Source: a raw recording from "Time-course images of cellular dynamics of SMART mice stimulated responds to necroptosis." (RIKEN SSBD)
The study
Primary peritoneal macrophages and embryonic fibroblasts from mice expressing SMART, an ECFP/Ypet FRET sensor built on an MLKL fragment, are filmed untreated or with cell-death stimuli, some with a RIPK3 inhibitor or lacking Ripk3 or Mlkl. The sensor's FRET/CFP ratio is designed to report RIPK3-MLKL activation by rising.

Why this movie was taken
It is the RIPK3-inhibitor condition in a set that also has untreated, BV6 + zVAD and Ripk3-/- cells. Wild-type mouse macrophages received 1 µM BV6 (IAP inhibitor), 20 µM zVAD (caspase inhibitor) and 5 µM GSK'872 (RIPK3 inhibitor); when, relative to this clip, is unknown. Widefield, 60x oil, 37 °C; small crop enlarged 2x, 0.107 µm/pixel, each panel about 42 µm wide. 20 frames, listed as 5 min apart (0 to 95 min), no timestamps. Left: summed CFP + FRET fluorescence. Right: same field, hue is FRET/CFP relative to bright pixels in the first two frames (blue 0.8 or less, cyan 0.95, green 1.1, yellow 1.25, red 1.4 or more); grey is too dim. Hue is unreliable in dim areas and at moving edges; bleaching is uncorrected.

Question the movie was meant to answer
How do the SMART ratio and the cells' shape behave over time under BV6 + zVAD when RIPK3 is inhibited?

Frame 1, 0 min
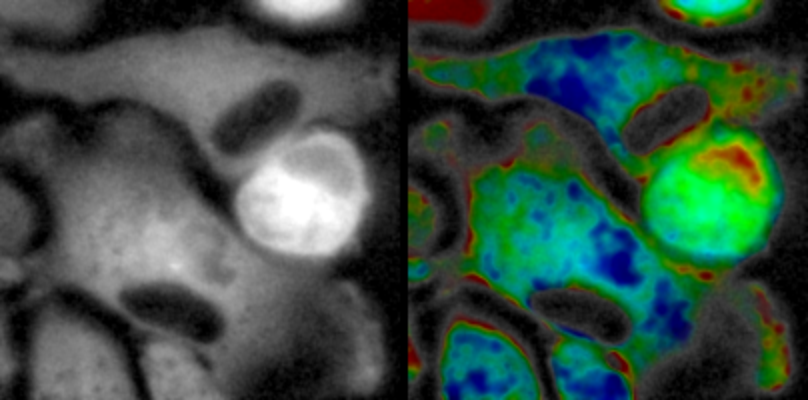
These are mouse peritoneal macrophages carrying SMART in their cytosol. BV6 removes cIAPs, which normally keep RIPK1 in check downstream of TNF receptor 1, and zVAD blocks caspase-8, which would otherwise drive apoptosis and restrain RIPK1 and RIPK3. In other mouse macrophages this pair alone kills through the cells' own TNF acting on TNF receptor 1 (PMC5059883). RIPK3 then phosphorylates MLKL, which oligomerizes and permeabilizes the plasma membrane, so cells swell and burst. GSK'872 blocks RIPK3's kinase activity and abolished the rise of a precursor of SMART in L929 cells (PMC6203740), so the test is whether SMART stays low and these cells stay intact despite the death stimulus.

At this first time point the cells hold their sensor, so their membranes are probably intact. Two large macrophages are spread and elongated, each with a sharply bounded oval that excludes the sensor, probably the nucleus. Their cytosol has a low, patchy ratio, with no sign of strong SMART activation.

One neighbour is rounded, about 14 µm across and much brighter, probably because it is thicker. Its cytosolic ratio is about 10% higher than that around the central cell's nucleus, and highest over a dimmer, off-centre region that may be its nucleus. Untreated and Ripk3-/- macrophages also read highest over their nuclei, so that peak is not evidence of RIPK3 activity. The higher cytosolic ratio could reflect thickness, poor attachment, stress or some early sensor activation; one frame cannot distinguish these. Change over time within each cell will be the better test.

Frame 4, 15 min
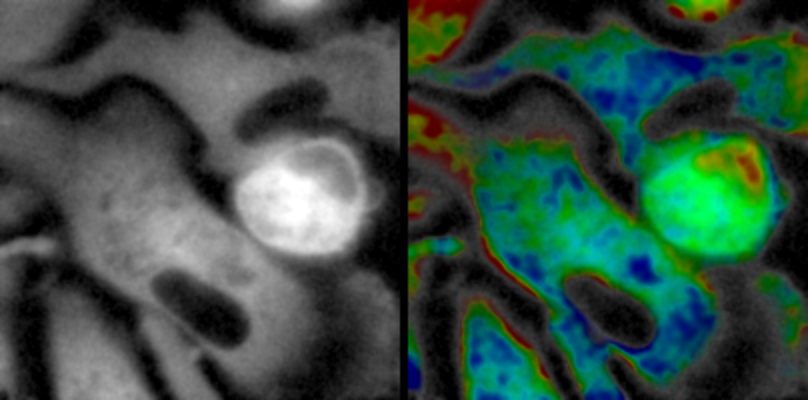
The spread macrophages stay alive and motile, with no sign that SMART activation is building. Over 15 minutes the central cell reshapes its body and both large cells carry their nuclei about 3 µm, while the upper cell's free margin turns from smooth to uneven. A neighbour also extends a thin process toward the central cell. This is probably actin-driven crawling and probing, which needs ATP and an intact membrane. Both large cells keep their cytosolic sensor and show neither rounding nor swelling. Their ratio remains low, and its patches rearrange without a sustained rise.

The rounded cell keeps its size, brightness and moderately higher ratio, and its off-centre peak dips by 5 min and only partly recovers, without spreading. That weakens the idea of progressing activation and favours a stable difference, such as cell thickness or an earlier stress. A faint bulge at its outer edge at 15 min could be a small bleb or an overlapping neighbour.

All this fits RIPK3 blockade, but cells that had not yet begun necroptosis could look the same.

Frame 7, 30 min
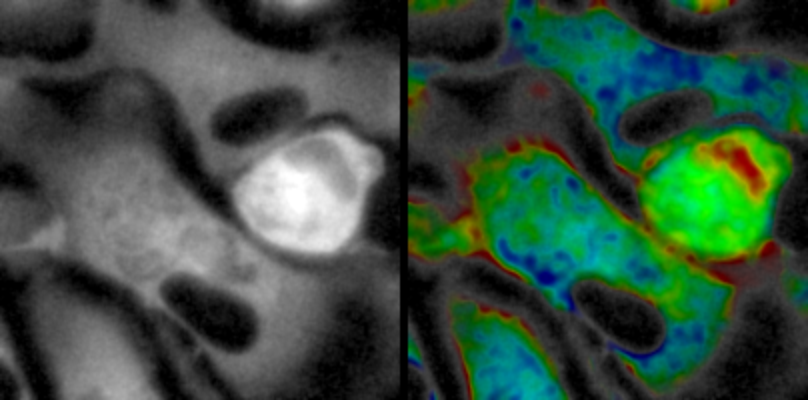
The rounded cell is still alive and reworking its surface, without the swelling or sensor loss expected of a necroptotic burst. Its faint outer bulge shrinks by 25 min, then a broader, sensor-filled protrusion about 2–3 µm across appears on the same side by 30 min, as the probable nucleus becomes narrower. This could be a bleb driven by cortical pressure or an actin-rich pseudopod; five-minute sampling cannot separate them.

Its cytosolic ratio edges up by about 4% between 15 and 30 min, with the highest values still over the dimmer region. The central macrophage's cytosol rises about as much, so weak SMART activation is possible but a shared change in signal or cell thickness is as likely.

The spread macrophages keep remodelling. At 20 min the central cell's far margin, facing the upper cell, carries a crescent of folded, sensor-filled cytoplasm, probably a ruffle, which has flattened into a dim sheet by 25 min. The upper cell's nucleus holds its place until 25 min and then moves back by about 3 µm, as the rounded cell beside it shifts the other way. Their cytosolic ratios remain low overall, still consistent with RIPK3 blockade.

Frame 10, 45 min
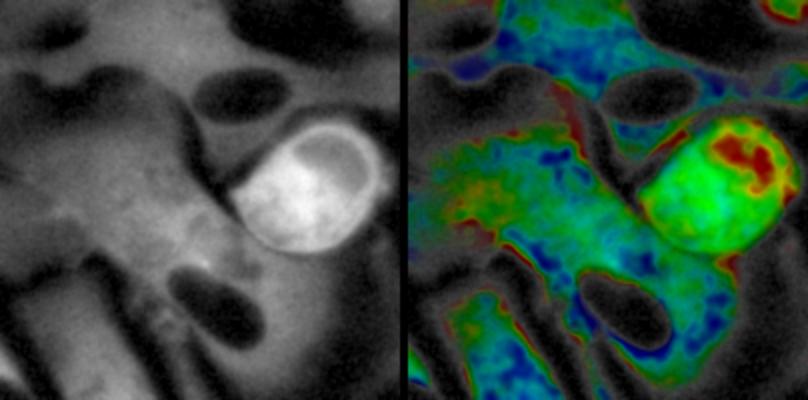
The rounded cell pulls its protrusion back by 35 min and smooths into an oval, while its probable nucleus widens again. That reversibility suggests a working actomyosin cortex, not terminal blebbing, and the cell keeps its sensor without clear swelling. Its ratio stays higher than its neighbours', but the peak over the dim region falls at 40 min and returns at 45 min, and the cytosol dips and recovers with it, so there is no steady rise. Weak SMART activation remains possible.

The spread macrophages keep crawling. The upper cell's nucleus turns and shifts, and by 45 min the gap between this cell and the central one narrows beside the rounded cell while reopening along the central cell's far margin, so contact is lost at one place as it is approached at another. The left neighbour's process curls into a bright hook at 40 min, probably a ruffle or folded tip, and has largely gone at 45 min, when the central cell's far end brightens again. The raised ratio there could reflect overlap or movement; most spread cytosol stays low, still consistent with RIPK3 blockade.

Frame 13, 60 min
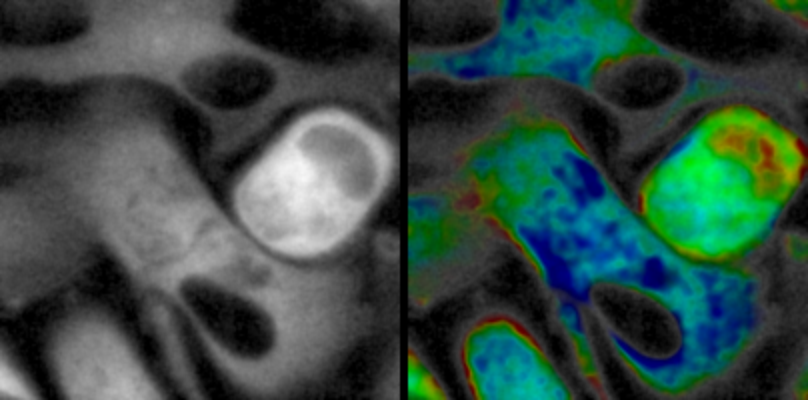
The rounded macrophage is not building SMART activation, but it is broadening. Its ratio falls across the cytosol by about 5% between 45 and 60 min, and the peak over its probable nucleus weakens until 55 min and stays below its 45 min level. This makes weak activation less likely. The cell keeps its sensor while its outline grows by more than a tenth, and its small pointed corner smooths away. This is probably partial spreading or flattening; a slow volume gain cannot be excluded. The central macrophage's cytosol also drops by 50 min and stays mostly low, so part of the fall may be shared, perhaps acceptor bleaching, which could hide a small true rise. Untreated and Ripk3-/- macrophages show a slow downward drift too.

The spread macrophages keep crawling. The central cell's far end narrows as the left neighbour's body becomes more distinct beside it, the upper cell's nucleus moves about 1.5 µm, and the lower neighbour draws back its end into a rounded tip. That tip's raised ratio is confined to its moving edge, while its interior stays low. Continued remodelling without a sudden swelling or sensor loss still fits RIPK3 blockade.

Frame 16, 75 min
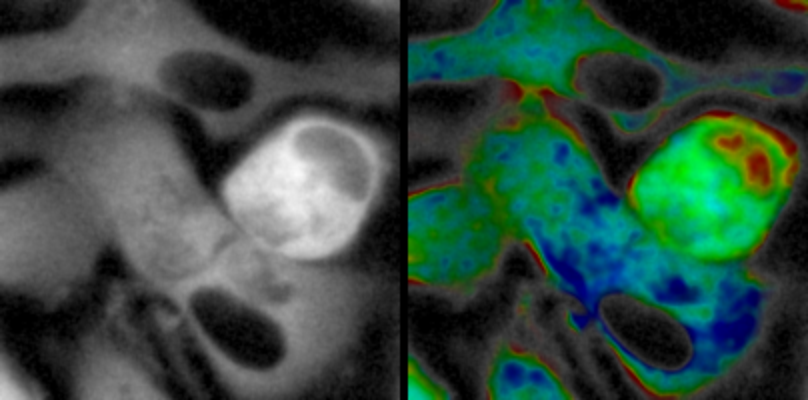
The macrophages are tightening their contacts and still crawling, with no move towards necroptotic lysis. The rounded cell shifts about 1 µm towards the central macrophage, and the dark gap between them closes by 65 min as its outline turns more angular. This could be adhesion, pushing or partial overlap. Its area hardly changes over these 15 minutes, as it shortens and widens, and it loses no sensor. Its cytosolic SMART ratio only fluctuates. Patches of high ratio over the probable nucleus strengthen again at 70 min but do not spread, and since healthy untreated macrophages also read highest over the nucleus, they say little about activation.

The upper cell's nucleus moves about 2 µm, and sensor-filled cytoplasm becomes more distinct around and beyond it, probably as that region thickens. The lower neighbour's tip withdraws about 3–4 µm, mostly after 65 min, while thin processes beside the central nucleus curl by 75 min, probably ruffling or retracting. The left neighbour's body gathers and brightens, and its ratio drifts down as it does so, which suggests that its earlier high values came partly from thin, dim cytoplasm. Active remodelling with intact cells remains consistent with RIPK3 blockade.

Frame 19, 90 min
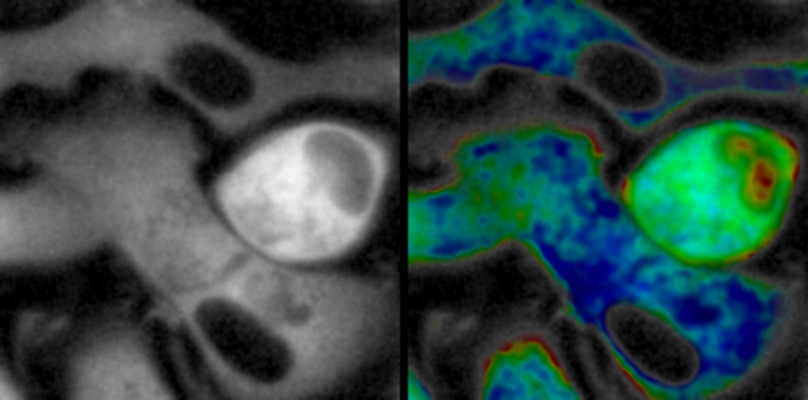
The macrophages are still rearranging their contacts instead of lysing. The central cell's far end loses its bright bridge with the upper cell by 80 min, leaving a thin, dim sheet between the two bodies. By 90 min dark gaps notch the boundary beside it, probably as a lamella flattens and then partly retracts or peels. The left neighbour draws up its lower margin against the central cell, while the lower neighbour's tip advances at 80 min, withdraws at 85 and partly returns.

The rounded cell separates from the central one again by 80 min, when a thin dark line returns between them, and it stretches about 1 µm into a pointed oval. It now covers about a third more area than at 0 min and is dimmer per unit area, while its total signal has not fallen. It is therefore spreading, flattening or slowly gaining volume, but not leaking sensor. Its SMART ratio drifts slightly down in the cytosol and the peak stays over the probable nucleus. The spread cells' ratios also fall, the central cell's lowest at 85 min with partial recovery. That shared fall suggests bleaching or changing thickness, so a small activation could be masked, but no strong or spreading rise appears, consistent with RIPK3 blockade.

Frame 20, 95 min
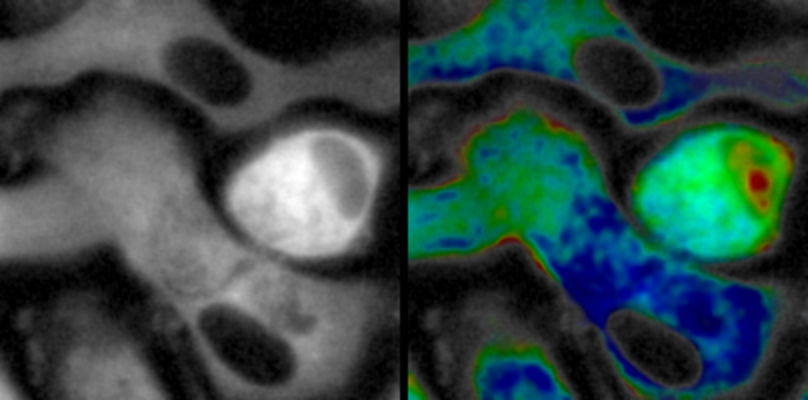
The macrophages pull further apart where they had been touching, and none lyses by this last frame. The rounded cell draws in by about 1.5 µm in length and 1 µm in width, losing some 15% of its area; its pointed end facing the central cell blunts, and the dark line between them widens. This is probably cortical contraction as adhesion is released, though a small focus shift could exaggerate it. It is the opposite of necroptotic swelling, and the cell keeps its sensor and grows brighter per unit area as it contracts.

The central cell's notched far margin becomes a smooth, rounded edge with a clear gap from the upper cell, supporting retraction of the thin sheet I described at 90 min. The lower neighbour's tip also withdraws.

The rounded cell's cytosolic SMART ratio slips by 2–3%, while its peak gathers into one compact spot over the probable nucleus. The central cell's far end rises slightly as it reshapes and brightens, but its main body falls to its lowest value.

Over 95 minutes, the absence of a sustained, spreading rise or lysis fits RIPK3 blockade. This clip alone cannot exclude necroptosis that had not yet started, or a small rise masked by bleaching.

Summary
BV6 removes cIAPs and zVAD blocks caspase-8. In other mouse macrophages this pair triggers necroptosis through endogenous TNF and TNF receptor 1 (PMC5059883): RIPK1 engages RIPK3, which phosphorylates MLKL, and the plasma membrane ruptures. GSK'872 should stop this pathway at RIPK3, and these macrophages behave accordingly.

From 0 to 30 min the spread cells crawl, probe and reposition their sensor-excluding ovals, probably nuclei. The rounded cell, already higher in SMART ratio, pushes out a protrusion by 30 min and withdraws it by 35 min, suggesting a working cortex. Its ratio edges up by 30 min, falls between 45 and 60 min, then fluctuates and drifts down; its highest values stay over its probable nucleus.

The rounded cell also broadens, covering about a third more area at 80–90 min than at 0 min while its total signal does not fall, then contracts by about 15% at 95 min. Spreading or flattening is likely; a slow, reversible volume gain is possible. It touches the central cell at 65–75 min and separates again from 80 min. At 90–95 min the central cell's thin sheet retracts from the upper cell. The main cells followed keep their sensor and none bursts. Much spread cytosol ends at a low ratio, and the rounded cell's cytosol ends about 5% lower than it began.

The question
Under RIPK3 inhibition, SMART shows no sustained, spreading rise, and the cells remodel without lysis. The 0, 30, 60 and 95 min frames show this best: the central cell's main body stays low and ends about 12% down, while the rounded cell's cytosol rises about 5%, then declines.

The companion clip with BV6 + zVAD alone shows what was avoided. There one macrophage rounds up, its ratio climbs by about 25% over 50 min, then falls as its fluorescence drops by nearly half between 60 and 65 min. Ripk3-/- cells given BV6 + zVAD instead drift down by about 6% in 95 min, as do untreated ones, so a slow fall needs no RIPK3. In L929 cells GSK'872 likewise prevented the SMART rise (PMC6203740).

The answer is still partial. Only a few cells are visible, treatment time is unknown in both drug-treated wild-type clips, and uncorrected bleaching could hide a rise of a few per cent. Protection by GSK'872 is the best explanation, but clips timed from drug addition, with many cells, are needed to establish it.

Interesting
1. The rounded cell's probable nucleus is only partly dim and reads highest in ratio. Untreated and Ripk3-/- macrophages show the same pattern, so RIPK3 activation is not needed to explain it. Whether it reflects overlying cytosol, background or a little nuclear sensor is open. Confocal sections with a DNA dye and a FRET-dead sensor would test it.

2. The central cell has a lengthwise ratio difference, present from the start and widest at 95 min: low around its nucleus, higher at the end touching the left neighbour. Thin processes of Ripk3-/- cells also read higher than their bodies, so thickness, dimness or autofluorescence are likelier than local RIPK3 signalling. A FRET-dead sensor and unlabelled cells would separate these.

3. The two spread cells carry their probable nuclei in opposite directions. The upper one ends about 7 µm away and turned by roughly 65°, after first moving about 3 µm the other way and back; the central one travels about 8–9 µm. The opposition rules out stage drift; cytoskeletal forces acting on the nuclei as the cells slide past each other are a plausible cause. DNA and tubulin labelling, with actomyosin, microtubule or LINC-complex disruption, would test this.

